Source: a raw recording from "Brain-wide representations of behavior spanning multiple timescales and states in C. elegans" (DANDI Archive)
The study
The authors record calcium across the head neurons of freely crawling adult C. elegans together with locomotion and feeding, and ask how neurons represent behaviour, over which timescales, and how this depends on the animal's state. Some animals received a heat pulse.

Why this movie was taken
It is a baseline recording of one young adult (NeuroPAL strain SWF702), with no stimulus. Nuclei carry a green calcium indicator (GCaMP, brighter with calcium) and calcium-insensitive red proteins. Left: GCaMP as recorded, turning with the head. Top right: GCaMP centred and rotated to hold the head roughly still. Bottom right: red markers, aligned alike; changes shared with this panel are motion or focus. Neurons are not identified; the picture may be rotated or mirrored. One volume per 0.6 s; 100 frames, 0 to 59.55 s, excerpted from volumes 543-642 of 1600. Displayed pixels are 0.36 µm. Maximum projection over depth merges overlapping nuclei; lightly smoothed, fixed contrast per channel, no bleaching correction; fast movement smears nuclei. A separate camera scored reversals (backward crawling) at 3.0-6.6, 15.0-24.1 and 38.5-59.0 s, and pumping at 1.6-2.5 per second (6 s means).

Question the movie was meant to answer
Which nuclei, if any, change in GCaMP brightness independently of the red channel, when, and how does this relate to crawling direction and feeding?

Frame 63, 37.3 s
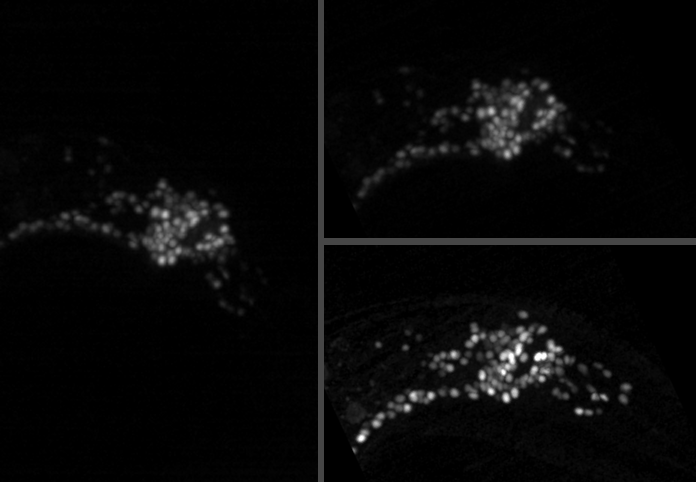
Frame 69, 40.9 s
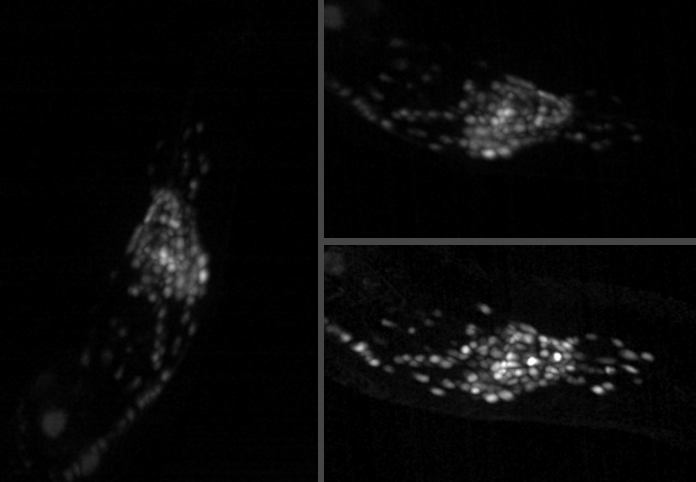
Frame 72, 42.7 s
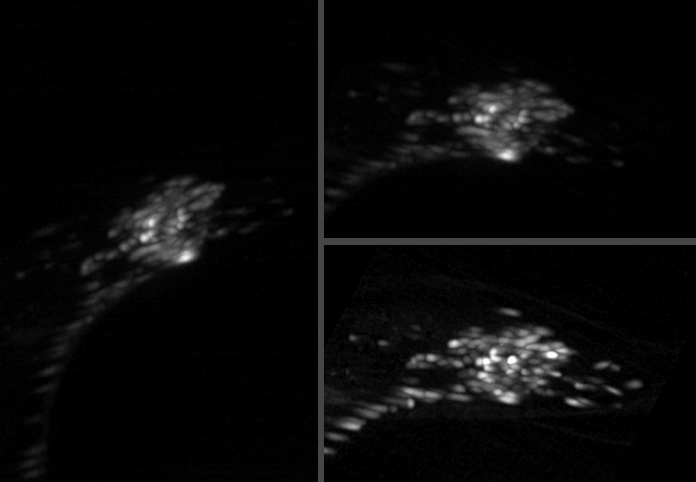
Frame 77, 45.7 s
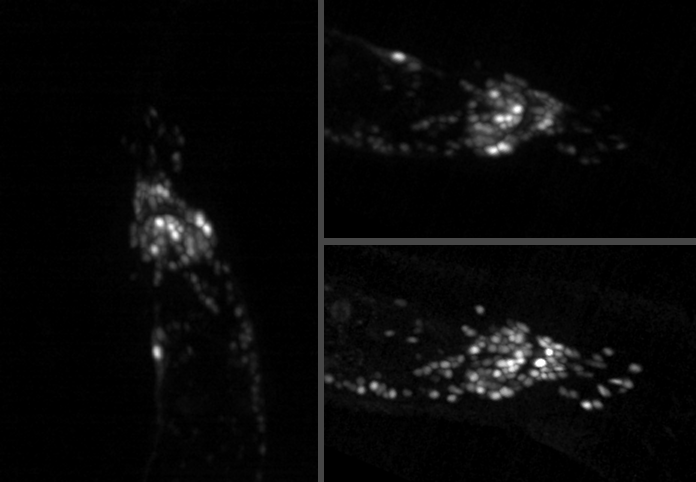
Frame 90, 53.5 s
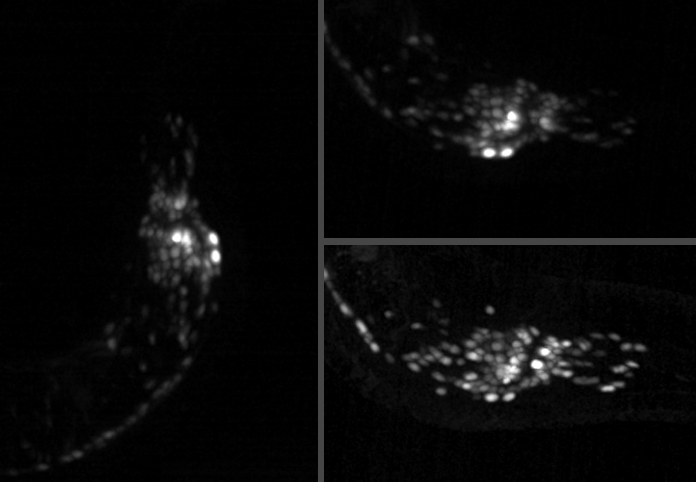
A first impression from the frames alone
Ordered non-neuronal calcium sequence: probable intestinal pulse, then a lone-cell flash like the head mesodermal cell. Seen: the two bodies shine in GCaMP at 39.1-40.3 s and are almost dark by 42.7 s. A lone cell, barely visible at 42.7 s, rivals the brightest neurons from 43.3 s and fades to faint by 53.5 s. Red stays faint in both. Similar large bodies are detectable in red in some later frames (about 47.5 s) while dark in GCaMP, so focus alone is a poor explanation. Known: an intestinal calcium wave starts the defecation cycle about every 50 s, and the head mesodermal cell spikes about 3 s later (PMC10349088). Inference: a brain recording incidentally reports a visceral rhythm, so non-neuronal cells could be mistaken for neurons or used as a free defecation clock. Only one event was captured.

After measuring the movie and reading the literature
Gut calcium pulse, then a lone-cell flash
Once, in one worm filmed for its brain activity, two large nuclei that look like gut nuclei lit up and about four seconds later a single long-armed cell behind the brain flashed, as expected from the known gut rhythm that drives defecation, though neither cell's identity nor the rhythm could be tested here.

The worm's gut runs a clock. About every 50 s a calcium wave crosses the intestine; about three seconds later the motor neuron AVL and a single non-neuronal cell, the head mesodermal cell (hmc), spike and the neck contracts (PMC10349088). Does one such cycle appear, unintended, in this brain recording?

What could not be tested comes first. Neither cell has a marker or NeuroPAL identity, no contraction was scored, and a 60 s excerpt (100 of 1600 volumes) cannot show a 50 s rhythm. Everything rests on one complete event in one worm.

The event itself holds. Two of two large discs behind the head, visible in red before and after, rise in green/red ratio from 0.17-0.33 to 2.0-2.5 at 39.1-40.9 s and are back near 0.4 at 43.3 s. A second reading of the upper disc was noisier, 0.24-0.58 outside the pulse. This excludes focus for the discs. At 43.3 s a lone dorsal cell jumps from at most 77 units to 826, peaks near 1,000 at 45.1 s and fades with a half-time of 3.8 s. A long process runs backwards from it. The delay is 3.6-5.4 s.

The lone cell's red is not constant, as first read: it follows green at 6-8%. A bright ventral neuron gives 4.7%, so bleed-through is likely, but red then cannot control for focus here. Maximum projection merges depths and may explain part of the second, dimmer spot beside the cell; it cannot create a rise in two discs with steady red, or a four-second delay, since a volume takes 0.6 s. A cell drifting in from outside the imaged depth is unlikely but not excluded.

Place, shape, order and a 13- to 17-fold rise fit hmc (12-fold published). Against it, the delay is somewhat longer than three seconds, the decay is much faster than the published 9.55 s, and the second spot is unexplained.

Other animals give mixed evidence. The pair appears in none of five. One has a gut pulse at 54.7 s with no flash seen up to 58.9 s, although one was due from about 57.7 s; the clip then ends. Another has a lone dorsal flash at 25.9 s, only about 3 s long, with the gut not clearly in view. Three show neither by eye.

The biology is known. What was not found in print is its appearance in a pan-neuronal brain strain; the source paper could not be opened. The value is a caution about non-neuronal cells and a possible defecation clock, testable in the full recordings.

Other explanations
Focus, motion or depth: under 3% for the two discs, because red is present in dark and bright frames. About 5% for the lone cell: red cannot exclude it, since it scales with green. Against it are the full-depth projection, neighbouring nuclei in view before the flash, a cell that stays visible for about 10 s while the head moves, and its process.

Lone cell is a neuron: about 10%. No identity was available. Its onset is 4.8 s into a reversal; no similar flash was seen by eye in the 15-24 s reversal, which argues against a simple reversal-linked neuron.

Lone cell is another mesodermal cell or dorsal neck muscle: about 5-10%. The second spot could be one.

Discs are not gut nuclei (e.g. coelomocytes): about 10%. Size, dark centre and position fit anterior gut.

Two unrelated events in this order by chance: about 10-15%, overlapping the above. With one complete event and one gut pulse without a visible flash, it is not excluded.

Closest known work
PMC10349088 (opened), the nearest: same cells, order, similar delay and amplitude, freely moving pumping adults; differs in targeted gut and AVL/hmc GCaMP, 4 frames per second, many cycles and slower hmc decay. Left as new: only that a pan-neuronal whole-brain strain appears to show it, once.

PMC4657007 (opened): backward movement coupled to the intestinal wave before expulsion; the passages read show no hmc or brain recording.

PMC13277833 (opened): same strain, defecation scored behaviourally, no hmc signal in the passages returned.

PMC9120479 (abstract only): AVL and DVB fire after the intestinal pacemaker.

PMC10484565 (tried, not available).

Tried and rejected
Automatic disc detection in red: too many false hits on ventral cord nuclei, so discs were placed by hand; one upper-disc placement failed (37.9 s).

Neck shortening as a sign of the anterior body contraction: disc-to-ganglion distance is confounded by bending; not measured systematically and not used, so the contraction is untested.

Automatic search for the brightest dorsal spot: jumped to ventral cord nuclei in frames 92-98; discarded.

Searches for non-neuronal defecation signals in whole-brain recordings found none.

